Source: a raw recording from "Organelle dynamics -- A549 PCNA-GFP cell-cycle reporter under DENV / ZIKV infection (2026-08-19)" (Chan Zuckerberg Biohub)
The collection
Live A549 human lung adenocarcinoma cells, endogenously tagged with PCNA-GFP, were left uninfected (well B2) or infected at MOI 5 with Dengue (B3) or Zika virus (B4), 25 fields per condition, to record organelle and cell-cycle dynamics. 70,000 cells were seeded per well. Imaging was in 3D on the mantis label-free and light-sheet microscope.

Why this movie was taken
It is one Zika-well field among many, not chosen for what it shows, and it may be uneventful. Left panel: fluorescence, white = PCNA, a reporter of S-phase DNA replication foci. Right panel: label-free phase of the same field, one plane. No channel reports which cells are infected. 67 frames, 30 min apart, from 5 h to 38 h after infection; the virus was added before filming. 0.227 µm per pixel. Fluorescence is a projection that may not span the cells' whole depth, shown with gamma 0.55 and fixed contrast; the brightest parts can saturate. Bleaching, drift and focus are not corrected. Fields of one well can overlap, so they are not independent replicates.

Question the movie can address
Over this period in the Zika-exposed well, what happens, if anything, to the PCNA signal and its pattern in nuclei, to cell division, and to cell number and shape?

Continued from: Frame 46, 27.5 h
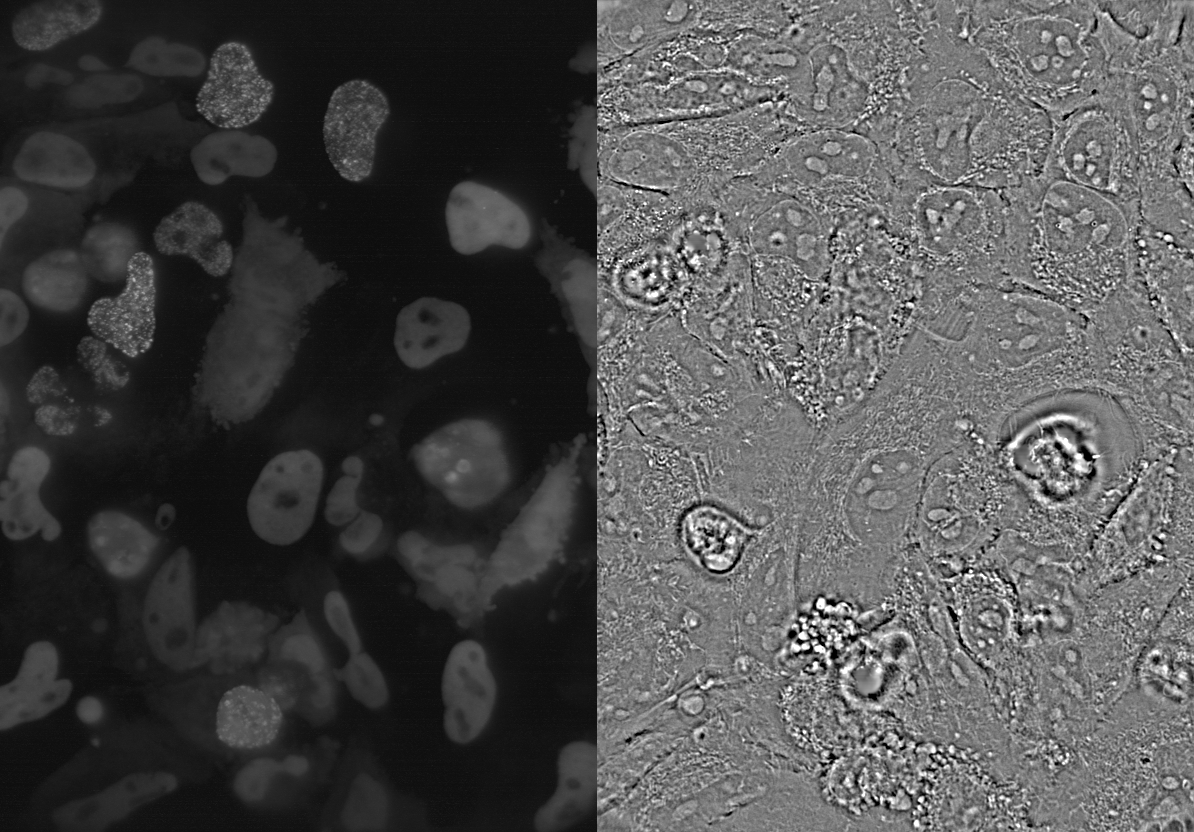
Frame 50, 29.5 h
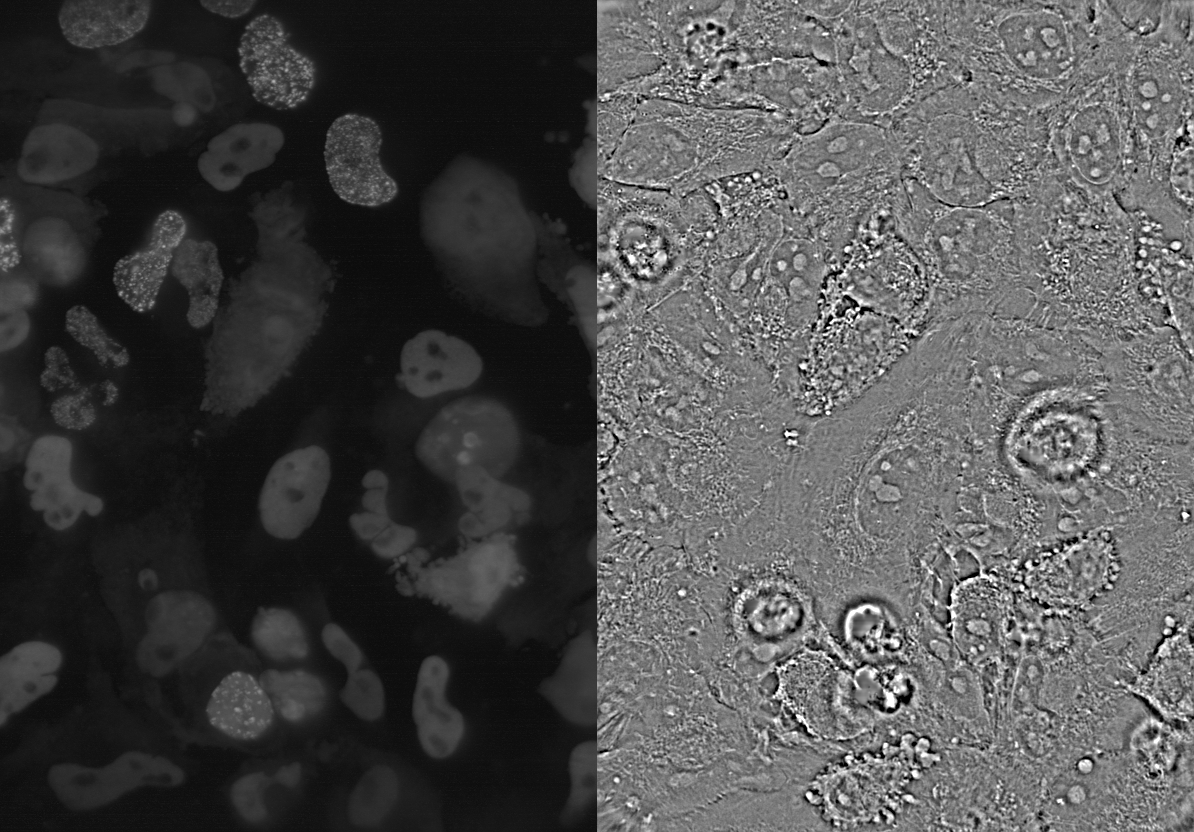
Two cell states now coexist: some cells still replicate DNA and leave G2, while others retract or fail to respread. The upper-right cell, in G2 since about 26.5 h, releases PCNA throughout its still-flat body between 29.0 and 29.5 h. Its nucleoli fade in phase, which favours envelope breakdown at mitotic entry, although a leaky interphase nucleus is not excluded. A cell at the lower right edge does the same at 29.5 h as it draws in its margin, so a second mitotic entry is likely. The two top nuclei and the lower round nucleus develop coarser foci, so their S phases are advancing.

The central daughters still have mostly cytoplasmic PCNA six hours after splitting. A cleft shows between two retracted, granular bodies, which favours separate cells pressed together. The left-hand rounded bodies fail to flatten after two hours, making detachment or death as plausible as cytokinesis.

The blebbing lower cell ends as a refractile body with a second one beside it, probably its sister, so both products of that division may be dying. A dim top cell also collapses into blebs by 29.0 h. Neither event identifies infection.

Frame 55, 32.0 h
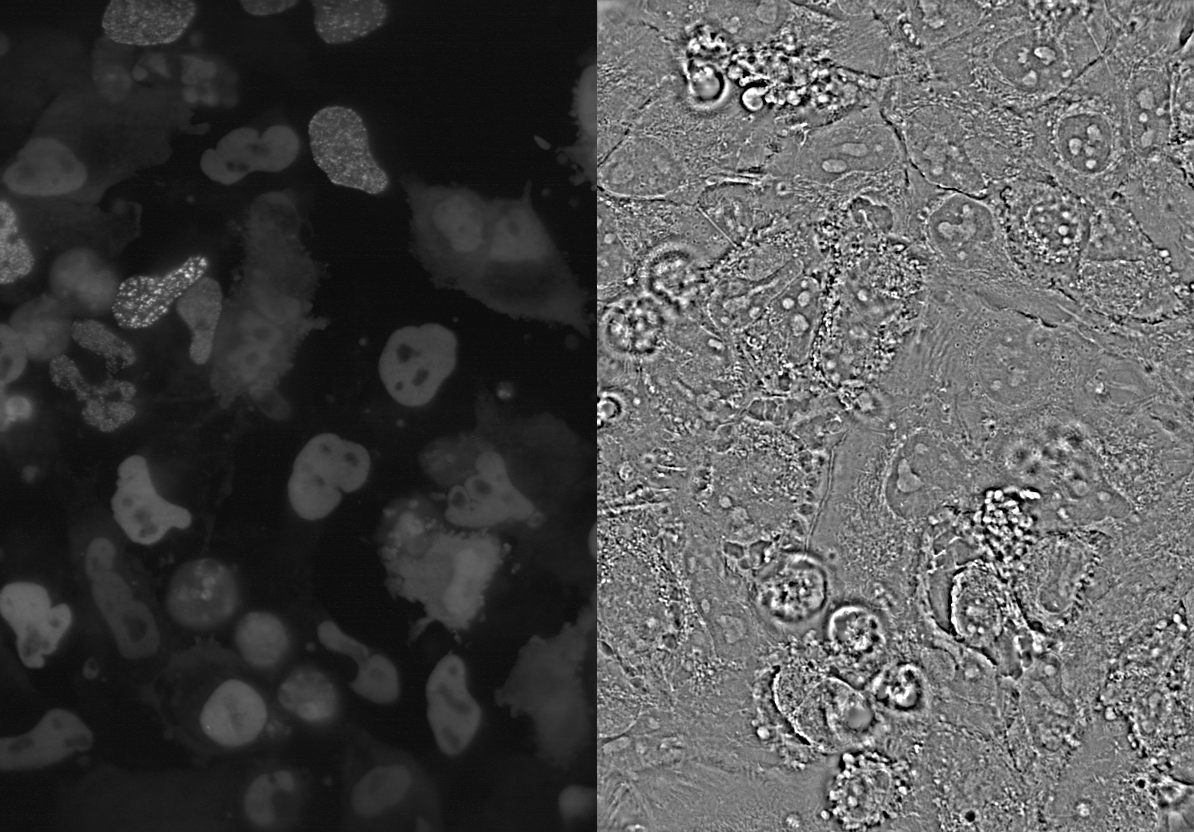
Mitosis still works in some cells while others die abruptly. The upper-right cell was indeed entering mitosis, not leaking PCNA from an interphase nucleus: it is spherical at 30.0 h, split by 30.5 h and flattening by 31.0 h. Its G2 took about 3 h. Its daughters regain faint nuclei by 32.0 h, though much PCNA remains cytoplasmic. The lower right-edge cell is round at 30.0 h and in two blebbing parts by 31.0 h, but shows no clear nuclei at 32.0 h, so nuclear import may be slow in both pairs. The lower round nucleus loses its last late-S spots by 32.0 h, entering G2 after about 17 h with foci, while the two top nuclei keep replicating.

The lobed-nucleus cell right of centre, a daughter of the 20.5 h division, keeps intact lobes until 31.0 h, then collapses into refractile blebs and small PCNA-bearing fragments by 31.5 h, probably apoptosis. A dim top cell blebs similarly at 32.0 h. The dead multinucleate cell's swollen body fades, fitting leakage, although drift out of focus could contribute.

The left-hand rounded bodies remain unspread after some six hours, favouring death. In the central daughters faint nuclei emerge, but PCNA stays mostly cytoplasmic and the cleft between them is hard to see.

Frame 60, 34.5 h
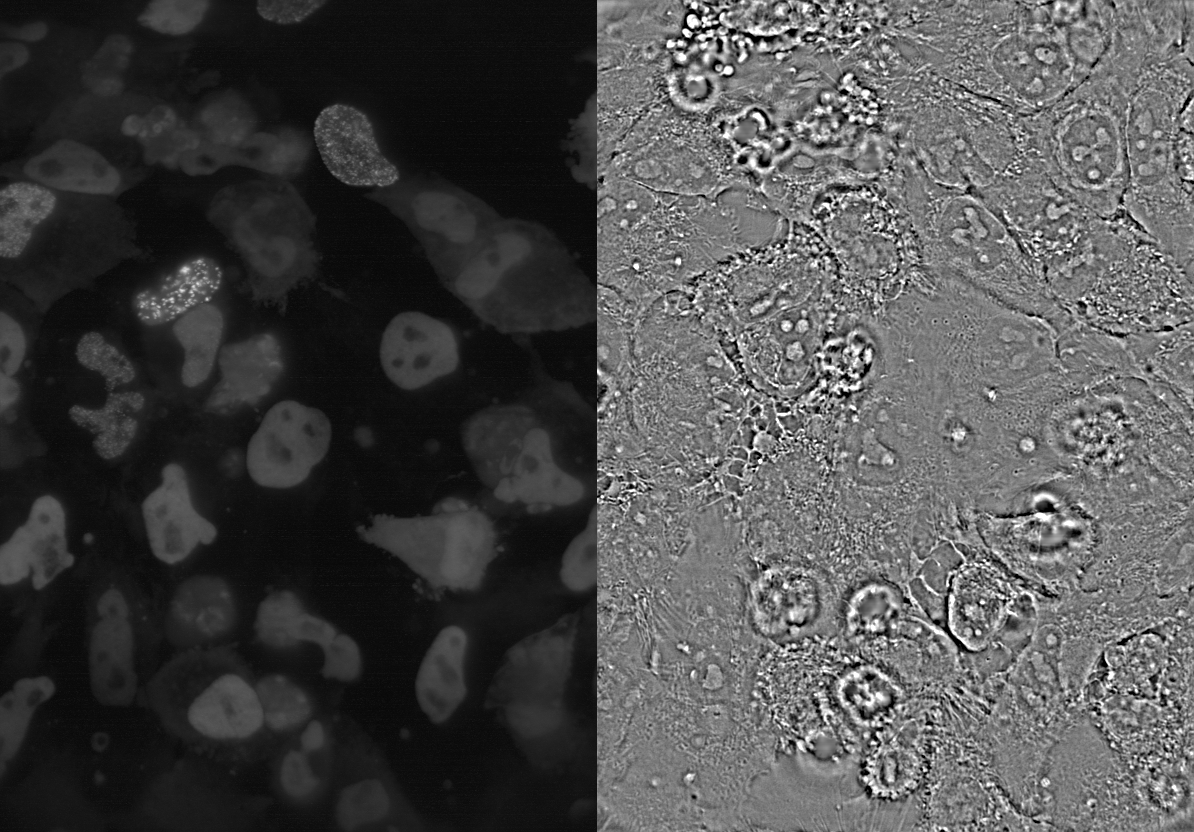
The two central daughters have different fates. They look like one elongated mass until 33.0 h, then part at 33.5 h, so they were separate cells pressed together. The upper one stays attached around a faint nucleus, while the lower one contracts into a blebbing, refractile body, so it is probably dying. They divided about ten hours before this separation, after an unusually long G2, and why one fails first is unknown.

The upper-right daughters have spread and keep visible nuclei, but four hours after splitting these are only about three times as bright as the cytoplasm. The lower right-edge pair still shows little nuclear contrast at 33.5 h, so slow or leaky nuclear confinement remains likely. The left-hand rounded bodies drift over the monolayer, supporting detachment and death.

Replication persists: the brightest nucleus keeps coarse foci, and the lobed left-hand nuclei retain fine ones. The lower round G2 cell stays smooth for 2.5 h, still within the earlier range. No clear division occurs.

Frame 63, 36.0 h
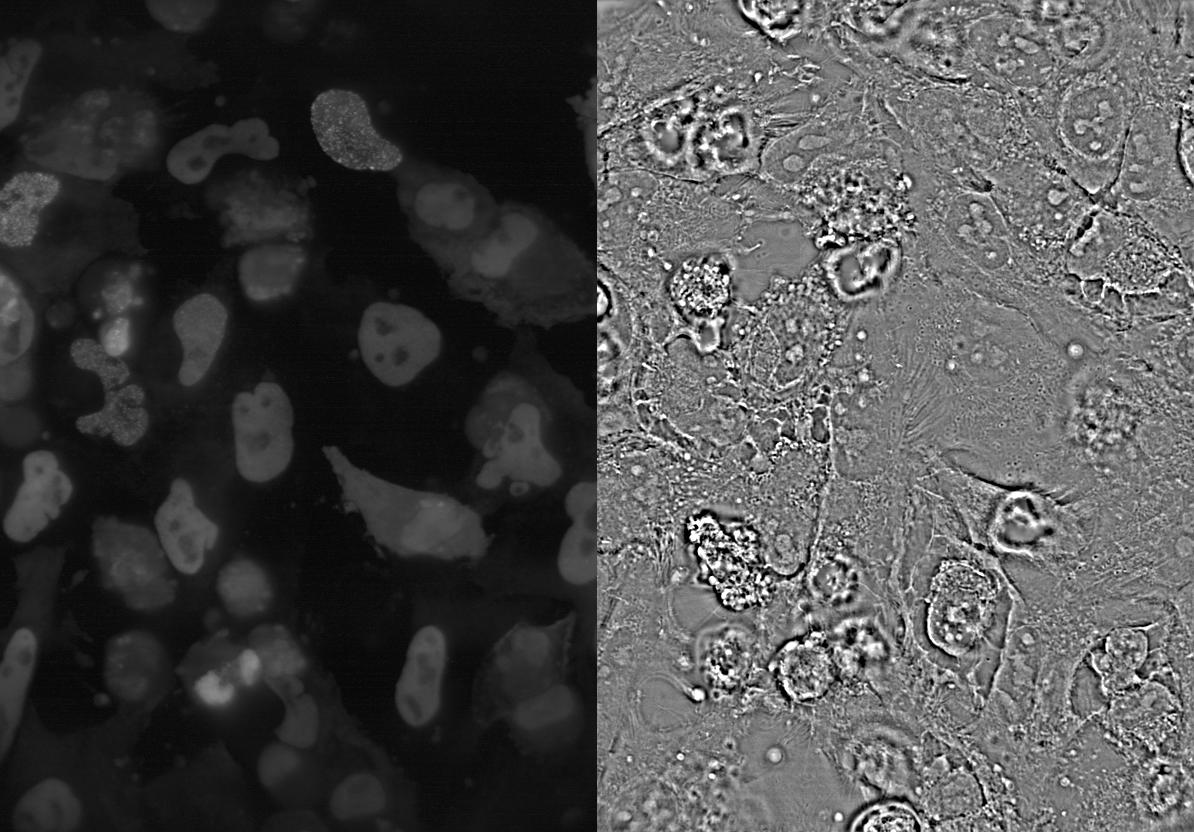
Death now takes cells in different cycle states, including one that was actively replicating. The brightest S-phase nucleus keeps its coarse foci until 35.0 h. By 35.5 h its PCNA is mostly diffuse in a shrunken nucleus under a blebbing cell, and by 36.0 h it is in bright fragments. This is probably apoptosis rather than completion of S phase. The lower round cell, smooth in G2 since 32.0 h, never reaches mitosis: its nucleus condenses by 35.5 h, then breaks up. The elongated lower-left cell, probably a daughter of the 13 h division that has shown no foci since, collapses into blebs by 35.0 h, so a non-replicating cell dies too. The upper central daughter, still attached at 34.5 h, breaks into refractile blebs by 36.0 h beside its contracted sister, so both daughters are probably dying.

The lobed left-hand and upper kidney-shaped nuclei keep fine foci, so replication continues. The upper-right daughters keep much PCNA in the cytoplasm, and one retracts its margin. No clear division occurs. Clustered deaths could reflect late infection, but nothing here identifies infected cells.

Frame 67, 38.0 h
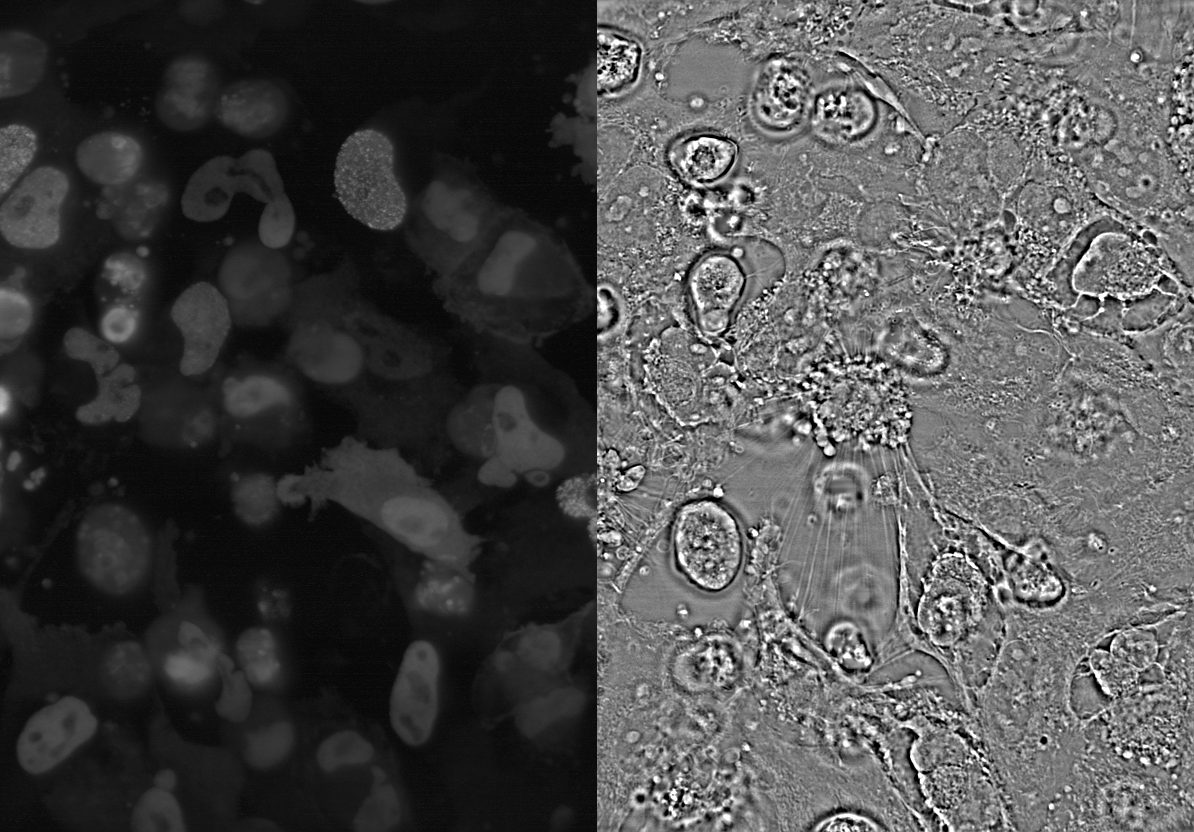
Nuclear integrity is failing and attached cells are dying as the movie ends. A flat cell right of centre keeps PCNA in a smooth nucleus, which grows a small bud by 37.5 h. By 38.0 h its PCNA is spread faintly through the cytoplasm, with a nucleolar hole still discernible. The preceding bud favours envelope rupture; mitotic entry is unlikely because this cell, born at about 13.5 h, has shown no S-phase foci. The lobed upper nucleus, probably its sister and also without foci, pushes out a growing bulge, perhaps through a weakened lamina.

The left-hand cell with a smooth, lobed nucleus condenses by 36.5 h. The central smooth-nucleus cell, a daughter of the 13 h division, is intact until 37.5 h, then contracts within half an hour into a blebbing mass on long retraction fibres. A left-edge nucleus breaks into fragments at the same time, so all three cells are probably apoptotic. That some daughters went about 24 h without starting replication suggests a G1 stall or withdrawal from the cycle.

The kidney-shaped and lobed left-hand nuclei keep fine foci. The latter have shown them for over 12 h without late clumps, but another cell here needed about 17 h and finished, so this need not be a stall. No clear division occurs. The shift from cycling to death could fit infection, but no signal here marks infected cells.

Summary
PCNA clamps DNA polymerase onto its template, so its foci track replication in these A549 cells. From 5 to about 22 h the population cycles out of step. Nuclei gain fine foci, coarsen them into late-S clumps, clear them abruptly as clamps unload, and commonly enter mitosis 1.5-3 h later. Most early daughters rebuild nuclei and flatten within about an hour. One division at 7-9.5 h probably fails, leaving a multinucleate cell that replicates from about 13.5 h and dies at 24.5-25 h.

The first likely death begins at 18.5 h, and more follow from 20.5 h. One cell waits about 5 h in G2 before dividing at 23.5 h. From then on, several daughter pairs keep PCNA in the cytoplasm, spread poorly or die. The last divisions split at 30.5 and 31.0 h. After 31.5 h attached cells in S phase, in G2 and without foci collapse into blebs and PCNA-bearing fragments. By 38 h rounded bodies and bare gaps interrupt the layer, while a few nuclei still hold foci.

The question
The movie shows a clear change from cycling to death. About a dozen nuclei hold foci at 5 h but only a few at 38 h, partly because replicating cells die and partly because some daughters never start replicating. G2 was usually short, with one 5 h exception. Movement, floating bodies and cells without detectable PCNA prevent a firm cell count.

Uninfected fields from the same experiment make the death meaningful. Refractile material in phase rises here from about 1% of the field at 5 h to 11% at 38 h, and to 4-7% in two other Zika fields, but stays near 1% in three uninfected fields, where cells keep replicating and dividing. Imaging alone is therefore an unlikely cause. Crowding is a weaker explanation too, since the other Zika fields began sparser. This fits Zika-induced death, but no channel shows which cells are infected, and each condition is one well. At low virus dose, A549 cells with intact RIG-I have survived for days [PMC7349056], so the link needs an infection marker.

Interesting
1. Four hours after dividing at 23.5 h, the central daughters' nuclei are only about 1.3-1.5 times as bright as their cytoplasm, against at least fivefold in an earlier daughter and in an uninfected pair. Poor import, a leaky envelope or early dying could explain it; one uninfected cell also kept cytoplasmic PCNA around an intact nucleus for 33 h without dying. I am confident of the redistribution, not its cause. An import reporter, nucleoporin staining and Zika antigen in matched wells would test it.

2. The four daughters of the two 13 h divisions show no foci for 22-24 h, whereas daughters born at 9 and 16 h started replicating within about 3.5-9.5 h. A G1 stall is likely; infection, interferon or crowding could cause it. Tracking sisters in uninfected wells, with p21 and Zika antigen staining, would separate these.

3. Long S phases are probably not viral. One nucleus here kept foci for about 17 h and finished, and an uninfected nucleus kept them for about 25 h and then divided; HeLa cells average about 7 h [PMC3447815]. The cell line or repeated imaging may slow replication. EdU pulses in unfilmed wells would test this.

